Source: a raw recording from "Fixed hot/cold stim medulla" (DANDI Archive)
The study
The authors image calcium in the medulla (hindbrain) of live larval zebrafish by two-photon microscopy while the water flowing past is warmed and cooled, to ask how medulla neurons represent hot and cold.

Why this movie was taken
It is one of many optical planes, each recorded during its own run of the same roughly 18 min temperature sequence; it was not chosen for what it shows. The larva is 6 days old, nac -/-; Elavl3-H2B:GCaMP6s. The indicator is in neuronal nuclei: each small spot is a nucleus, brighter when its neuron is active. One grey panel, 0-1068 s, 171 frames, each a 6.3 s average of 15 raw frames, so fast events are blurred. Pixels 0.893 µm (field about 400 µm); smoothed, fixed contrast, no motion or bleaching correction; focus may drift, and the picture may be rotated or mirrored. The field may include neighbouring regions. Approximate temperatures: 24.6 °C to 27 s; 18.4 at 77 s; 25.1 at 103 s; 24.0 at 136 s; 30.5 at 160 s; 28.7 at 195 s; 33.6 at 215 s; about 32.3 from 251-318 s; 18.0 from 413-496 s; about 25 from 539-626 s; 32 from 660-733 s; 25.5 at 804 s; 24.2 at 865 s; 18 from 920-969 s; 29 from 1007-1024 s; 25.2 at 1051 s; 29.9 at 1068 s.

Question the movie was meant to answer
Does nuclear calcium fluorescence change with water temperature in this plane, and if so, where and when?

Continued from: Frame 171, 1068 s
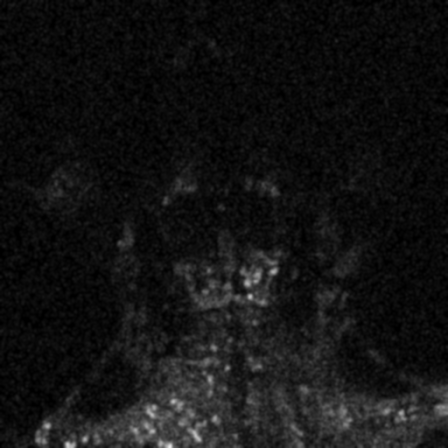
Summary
In work on other larvae, trigeminal sensory neurons carry skin temperature to the hindbrain, where medullary neurons encode level or change. Here, cold recruited many neurons and warmth fewer. The baseline at 0 s was quiet apart from the paired clusters at the caudal end of the medulla and some cells in the broad rostral tissue. Cooling recruited broad-tissue neurons first (38-75 s, 364-383 s, 885-905 s), then transverse-band and lateral neurons near 18-20 °C. At the 18 °C hold the bands stayed bright for about half a minute, then weakened before rewarming (452-490 s, 955 s), so much of the response adapts. A lateral broad-tissue nucleus lasted about 50 s; a midline nucleus and two cells of one paired cluster lasted through the 413-496 s hold. Warmth sustained a few midline nuclei (157-251 s, 653-741 s) and drew bursts of a frame or two from the midline groups at 163-170, 207, 220, 647, 659, 1024 and 1068 s, all near 29-34 °C. The paired clusters dimmed with each warming. Trigeminal drive probably causes much of the cold response, but swimming, arousal and tissue movement were not separated from it.

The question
Yes for cold, less surely for warmth. Nuclear calcium rose with cold in all three coolings, in broad tissue, bands, midline groups and lateral columns, with a similar early-to-late order. The clearest evidence is 446 s (18 °C) against 251 s (32 °C) and 773 s (about 28 °C): the bands keep similar outlines, yet many more nuclei are bright in cold. Other planes of this fish and a plane from another larva also brighten in each cooling and decline within the holds, so a focus drift peculiar to this plane is not the cause. The midline bursts are probably real activity, since they vanish within a frame or two at similar focus and much the same cells return, but they are too brief to report temperature itself. The tissue shifts by a few micrometres with each temperature change, so slower changes near 25-34 °C remain uncertain, as do the anatomical identities, including the broad tissue.

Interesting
1. Two nuclei about 14 µm apart beside the midline groups behave differently. One rose early in the first and third coolings but only briefly and weakly in the second, then strengthened during that hold until rewarming. The other peaked late in each cooling or just after it and, in both 18 °C holds, faded while the water was still cold. This could mean separate onset, transient and sustained channels side by side, with responses that vary between trials. I am moderately sure they are distinct cells. Varying cooling rate and final temperature independently, with volumetric tracking, would test their tuning.

2. The paired clusters dimmed at 157-176, 207-226, 634-678, 986-1024 and 1068 s and partly recovered while the water stayed near 32 °C. Heat or fast warming might suppress tonic activity. Confidence is low: their brightness falls as the plane shifts even at neutral temperature, although they stay somewhat dimmer in heat at comparable focus. Imaging with a calcium-insensitive nuclear reference marker would separate suppression from movement.

3. The midline bursts involve much the same cells each time, more strongly on one side, and hardly overlap the midline cells lit in cold. They could be swim or turn commands made likelier by warmth, or phasic warm input on one side; a tilted plane or uneven flow could add to the asymmetry. Confidence is moderate that they are bursts and low about their cause. Recording tail movements, reversing the flow and imaging several fish in volume would distinguish these.

